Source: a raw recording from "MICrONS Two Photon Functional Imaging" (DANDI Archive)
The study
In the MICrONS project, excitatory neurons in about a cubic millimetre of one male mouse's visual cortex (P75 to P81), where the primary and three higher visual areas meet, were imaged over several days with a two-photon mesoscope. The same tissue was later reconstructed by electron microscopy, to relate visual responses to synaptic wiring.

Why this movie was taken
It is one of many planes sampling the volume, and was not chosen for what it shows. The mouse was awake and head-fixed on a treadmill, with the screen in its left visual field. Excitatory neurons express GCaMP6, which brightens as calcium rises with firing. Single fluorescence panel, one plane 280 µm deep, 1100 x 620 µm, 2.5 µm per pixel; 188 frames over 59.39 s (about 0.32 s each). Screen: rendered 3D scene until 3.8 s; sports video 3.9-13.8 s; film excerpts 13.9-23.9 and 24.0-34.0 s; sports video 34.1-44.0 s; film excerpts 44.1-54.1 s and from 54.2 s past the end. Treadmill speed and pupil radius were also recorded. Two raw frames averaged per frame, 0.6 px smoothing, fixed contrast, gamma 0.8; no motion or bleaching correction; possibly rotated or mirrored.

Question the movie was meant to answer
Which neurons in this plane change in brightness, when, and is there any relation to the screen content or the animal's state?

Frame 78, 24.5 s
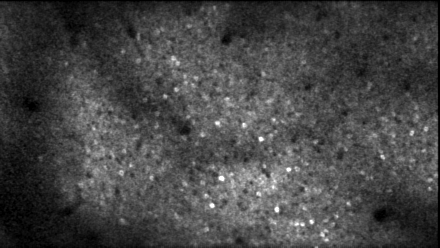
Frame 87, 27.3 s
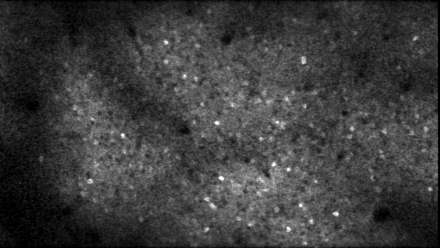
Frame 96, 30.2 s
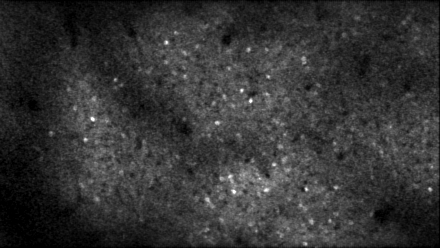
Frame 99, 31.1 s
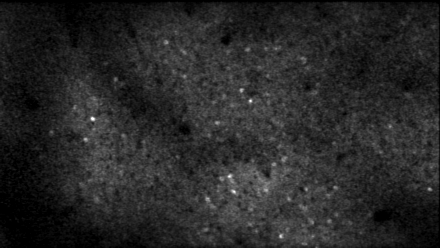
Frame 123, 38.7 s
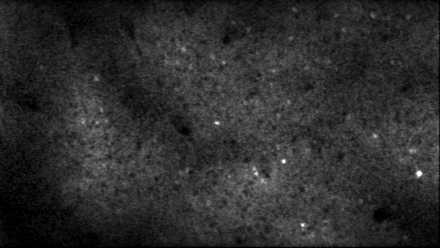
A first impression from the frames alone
The cortex enters its quiet spell by freezing and dimming its active set, without the usual turnover. Elsewhere in the movie cells replace one another within a second or two. From 30.5 to 32.1 s many of the same somata stay recognisable and fade together with the neuropil, and by 33.7 s only a few, including two neighbours in the lower cluster, remain. Nearly simultaneous loss of drive followed by calcium clearance would do this, as would a shared optical loss from blood volume or focus. The two predict different things: clearance should lower each cell towards its own baseline with indicator kinetics, while absorption should scale baseline and signal by one factor. This shutdown is separate from the slow pupil association.

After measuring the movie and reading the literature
Visual cortex nearly stops starting new activity
For about four seconds almost none of the neurons in one sheet of mouse visual cortex began a new burst of activity, so those already glowing simply faded at about the calcium sensor's usual pace; why they paused is not known.

First, what could not be settled. The cause of this quiet spell is untested: film frames, full-rate pupil and the seven simultaneous fields are not in the files. The arousal link is weaker than I first thought. Pooled over six movies, brightness tends to fall as the pupil widens (mean r -0.41, p = 0.0008), but no single movie reaches significance alone, and 3 of 6 near-halts come from a recording with a steady small pupil.

What is seen is firm. Somata in this plane start new calcium events throughout the first 29 seconds. At 30 s that nearly stops: 0 of 466 detected somata, and 0 of 1165 candidates, pass the onset criterion until 34 s, while shuffled timing never leaves a gap longer than one frame. Without preselecting cells, brightening spots fall from about 40 to 3.6 per frame while dimming spots stay at their usual rate. The change is a lack of starts, not extra fading. Pasted-in events are recovered 51-78% of the time, so the gap is not blindness, but it is not absolute either: one cell in the lower cluster brightens again at 32.7 s just below criterion, part of the pair the reader noticed.

The lit cells then fade in place. Their decay, 2.15 s, resembles isolated events (2.29 s), though a higher baseline choice makes it faster than they are (1.75 against 2.13 s). Shared optical loss fits worse. Dividing it out makes decays slower than isolated ones under every setting tried, marginally so in one (p = 0.05). Cells fall to about 0.28 and background to about 0.6, the vessel shadow does not deepen, and photon noise keeps its slope. Some absorption in the background remains possible. 'Freezing' is thus the ordinary look of an indicator when onsets stop, and turnover elsewhere is slower than the reader thought.

The reader called the event separate from the pupil. That is not established: the pupil widens sharply across the bins meeting at 30 s, with a slight treadmill twitch. The reverse, that dilation causes it, is not established either.

Two of five other movies show near-halts, five events, none as complete. The source passages searched do not report it. The nearest opened work finds arousal hyperpolarizing V1 and LM (PMC5883328), and two-photon work finds subsets suppressed (PMC11136495). What is left is how nearly complete this halt was, in one event in one mouse.

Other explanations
1. Blood-volume absorption (0.05 as main cause). For: arousal raises blood volume (PMC5883328); most of the background falls by a nearly common factor of 0.61-0.62, with a zero level of about 150. Against: cells fall further and with other kinetics; vessel shadow does not deepen (0.614 darkest, 0.611 brightest local bin); brightening spots vanish while dimming spots stay normal. A share in the background is possible.
2. Focus, laser or detector change (0.03). For: small lateral step just before; no z reference. Against: photon-noise slope 32.9 before, 31.1 after; soma kinetics; dark landmarks unchanged.
3. Film content within the excerpt of 24-34 s (0.2 as trigger). Not testable: screen frames not supplied. Activity stays low through the clip change at 34.1 s, with only a small burst.
4. Endogenous population fluctuation independent of the pupil (0.35 as cause). For: 3 of 6 near-halts occur in a recording with a steady small pupil. Against: pooled pupil relation.
5. Missed detection in dim frames: rejected as the whole account (injection recovery 51-78%).

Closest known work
Nearest: PMC5883328 (opened, passages). Voltage imaging: arousal depolarizes then hyperpolarizes V1 and only hyperpolarizes LM; pupil informative when stationary. Same areas and sign. Differs: widefield, averaged filters, mainly running.
PMC11136495 (opened, passages): two-photon mesoscale; some cells suppressed, or active before then suppressed, during arousal. Same: single-cell suppression. Differs: subsets; average pupil correlation in VISp positive.
PMC8758143 (opened, passages): chandelier cells active together with pupil dilation; candidate mechanism only.
PMC10089924 (opened, passages): on stationary dilations arousal-associated activity rises first, then falls. Opposite first sign.
PMC11093384 (opened, passages): mouse dLGN spiking coupled to pupil phase, also during movies.
PMC8853659 (opened, passages): human MEG and pupil; distant.
PMC5105162 (not opened, abstract): noradrenergic axons track rapid dilations.
Left as new: only the near-completeness of the onset halt at single-cell level, in 1 main event and 5 less complete ones, one mouse.

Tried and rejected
Arousal as a firm explanation: my first pooled test used only the five movies with a mobile pupil (mean r -0.52). With all six it is -0.41, and no movie alone is significant, so the claim is narrowed. Falls with widening pupil: 15 of 27; about 9.7 expected from the share of time the pupil widens in each movie (hand sum), so only a modest excess. The dilation-start finder missed the main event, whose rise begins slowly.
Pixel-ratio test for a single factor: not decisive. Threshold of 3 SD with quiet noise gave 27 onsets/s, roughly the Gaussian chance rate, so uninformative. rec_15988230 has a 5.4 s onset-free run but only 3.3 onsets/s on average, not comparable. Other falls in the main movie (1.9, 49.5, 53.0 s) keep 22-28 onsets/s.
Processing: averaging two raw frames (0.32 s), 0.6 px smoothing, gamma and fixed contrast cannot remove onsets for 4 s; gamma was inverted, and few pixels touch the limits (0.05% high, 1.3% low). Low clipping slightly understates the fall at dark edges. Single-plane: no projection. The 59 s excerpt limits how often such halts can be counted.
Could not be run: stimulus frames, pupil at full rate, simultaneous depths, z-drift reference.

